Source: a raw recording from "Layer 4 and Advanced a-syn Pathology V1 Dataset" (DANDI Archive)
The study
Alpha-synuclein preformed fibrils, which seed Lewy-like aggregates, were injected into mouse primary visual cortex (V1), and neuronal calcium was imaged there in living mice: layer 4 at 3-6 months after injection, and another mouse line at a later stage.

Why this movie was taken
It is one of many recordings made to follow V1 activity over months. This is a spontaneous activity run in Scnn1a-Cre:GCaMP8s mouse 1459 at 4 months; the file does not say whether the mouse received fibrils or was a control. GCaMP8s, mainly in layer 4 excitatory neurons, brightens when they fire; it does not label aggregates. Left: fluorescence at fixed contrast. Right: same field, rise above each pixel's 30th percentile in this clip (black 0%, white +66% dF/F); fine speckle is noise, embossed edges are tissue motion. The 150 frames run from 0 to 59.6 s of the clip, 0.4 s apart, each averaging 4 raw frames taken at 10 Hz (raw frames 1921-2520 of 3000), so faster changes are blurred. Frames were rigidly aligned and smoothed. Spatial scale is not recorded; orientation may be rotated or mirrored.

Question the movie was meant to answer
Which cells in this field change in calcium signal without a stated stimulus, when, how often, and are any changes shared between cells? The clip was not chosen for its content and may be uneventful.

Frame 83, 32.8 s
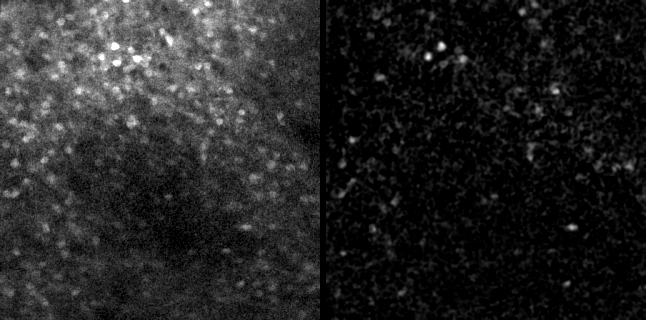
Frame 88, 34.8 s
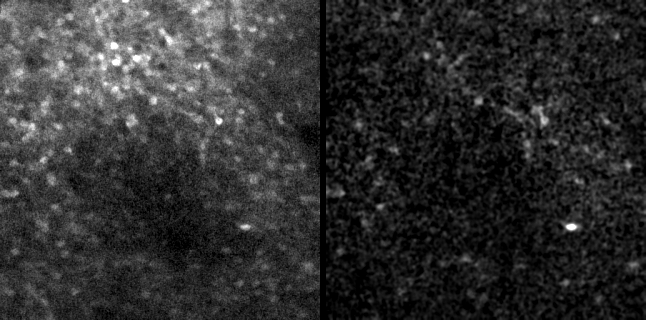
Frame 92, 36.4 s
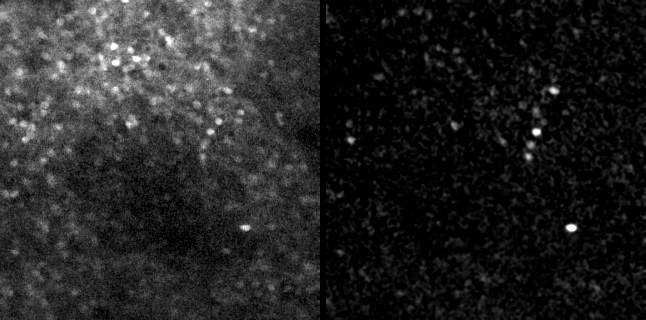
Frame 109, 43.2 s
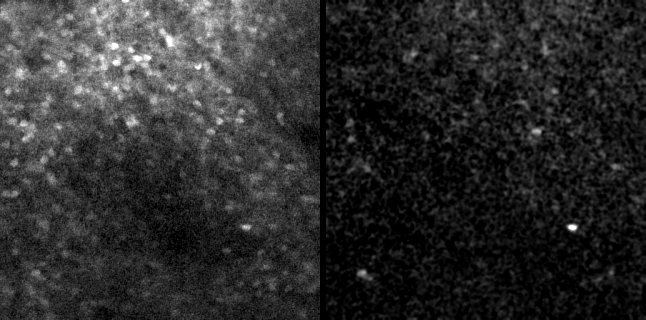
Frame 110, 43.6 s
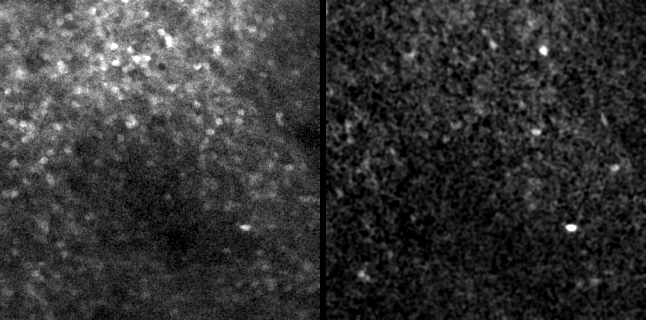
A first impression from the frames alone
One neuron stays raised for most of the last 27 s. Seen: inconspicuous for the first 32 s, it climbs over about 3 s to more than twice its resting level, stays high to about 47 s, drops by more than half by 49.2 s, recovers by 50.8 s and wanes to the end. Established: GCaMP8s decays much faster than this plateau, so renewed calcium entry is likely. Inference: persistent input, unusual excitability, or a different cell type. The quick drop and recovery argue against simple failure of calcium clearance. Whether such cells relate to pathology is unknown here.

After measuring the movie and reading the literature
One V1 cell stays active for half a minute
One cell in mouse visual cortex stayed bright for about 28 seconds with at least one clear drop and recovery; it is among the most extreme of 378 active cells measured, but shorter or weaker versions occur in every recording checked, so it looks like the far end of ordinary slow activity.

What could not be tested comes first: there is no fibril or control label, no aggregate stain, no electrical or unaveraged trace, no behaviour, and no match to the same field in this mouse's other runs (positive control passed). Cause is therefore inference.

The event is real. A compact cell at rest for about 32 s climbs over about 4 s to +144%, falls to +37% at 49-50 s, recovers to +94% within 2 s, and ends the clip at +38%. It spends 27.6 s above +25%. The surrounding tissue is flat and the spot stays in place; its step is a robust z of 21.8 among 313 spots.

Could processing have made it? The right panel's clipping flattens its peak, but the trace comes from the nearly unsaturated left panel. Averaging four frames cannot create a plateau, though it hides separate spikes and blurs onsets. The 60 s excerpt from 300 s cuts off the end, so 28 s is a minimum, and the same cut affects comparison cells. The percentage depends on an estimated dark level.

Some evidence goes against my first reading. Fast changes in the trace partly follow annulus brightness (r 0.49) and frame quality (r -0.51). After brightness corrections the bump at 44 s becomes small and tentative; the drop and recovery near 50 s stand in all four. That one recovery supports renewed calcium entry, since a single decaying event does not climb again. Cells in this dataset can fall to half within 0.4-1.2 s, though this cell's own falls are slower (tau 2.5-9.8 s).

Is it unusual? Partly. On size and length together (peak at least 1.15, run at least 20 s) it is one of 3 among 378 active cells; the others are in 2 of the 5 other movies. Runs of 10 s or more are common: 103 of 345 active cells in 5 of 5 other movies, against 0 of 1800 off-cell points. Runs of 20 s or more occur in 20 of 345 cells in 4 of 5; rec_16238801 has none. So I claim the tail of a common behaviour in these six clips from three mice, and nothing about fibrils. The two other runs of this mouse have the highest share of long-run cells, which could be mouse, field or state.

The nearest paper opened, PMC6458908, shows single frontal-cortex neurons changing firing over tens of seconds to minutes, largely with arousal. PMC8643497 reports more frequent, larger transients after fibril seeding in S1, a different result. No source paper was found. What is left as new is one instance in V1. Ordinary slow activity: about 80%.

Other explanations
1) Motion or focus creating the plateau: about 2%. Against: flat annulus, fixed centroid, no common step. No z-stack exists, so axial drift is excluded only indirectly; some fast wiggle is shared with field brightness.
2) Altered excitability or calcium handling linked to alpha-synuclein: about 5%. For: hyperactivity after fibril seeding in S1 (PMC8643497); this cell is extreme (3 of 378). Against: treatment unknown, no aggregate label; long runs occur in all three mice. If all three had fibrils, this comparison would not exclude it.
3) Different cell type (interneuron or glia): about 7%. For: compact body, climb over about 4 s. Against: driver mainly labels layer 4 excitatory neurons. Not tested.
4) One large event with passive slow decay: about 3%. Against: the recovery at 51 s survives every brightness correction; the 44 s bump is weak evidence. Slow falls (tau 2.5-9.8 s) are for it.
5) Reporter overload or transgenic aberrant activity: about 3%, not testable.

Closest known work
PMC6458908 (opened, passages) is nearest: silicon-probe spikes in mouse frontal cortex fluctuate over tens of seconds to minutes, more than spike intervals explain, and largely with arousal; it cites slow arousal coupling in V1. Same: slow single-neuron fluctuation. Differs: spikes, frontal cortex, no fibrils, no single 28 s calcium plateau. PMC8643497 (opened, passages): awake S1 layer 2/3 GCaMP6s, 9 months after striatal fibrils; more frequent, larger transients, unchanged decay kinetics; passages read report no tens-of-seconds plateaus. PMC10060165 (opened, passages): jGCaMP8s is fast-rise, slow-decay; half-decay near 198 ms is for fly visual responses, and the mouse value was not in the passages read. PMC5766587 (abstract only): isolated mouse somatosensory cortex fires on timescales up to tens of seconds. Left as new: only this instance in V1 calcium data.

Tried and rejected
Motion and focus as cause: not supported. Right-panel clipping as source of the plateau: rejected from the left panel. Counting artefact: off-cell null 0 of 1800. Three re-rises, as I first claimed: withdrawn; one is robust (51 s), one tentative (44 s), and 36 s is the first peak. Partner cells: slow correlations 0.73 (y131, x211) and 0.61 (y90, x228), with different waveforms; among 313 slow 60 s traces this is not evidence of coupling. Re-finding the field in the mouse's other runs: failed (scores at most 7.0, no better than other mice; positive control 36, or 20 with a 3 degree rotation). Half-fall times: medians 2.2-3.6 s, minima 0.4-1.2 s by movie.

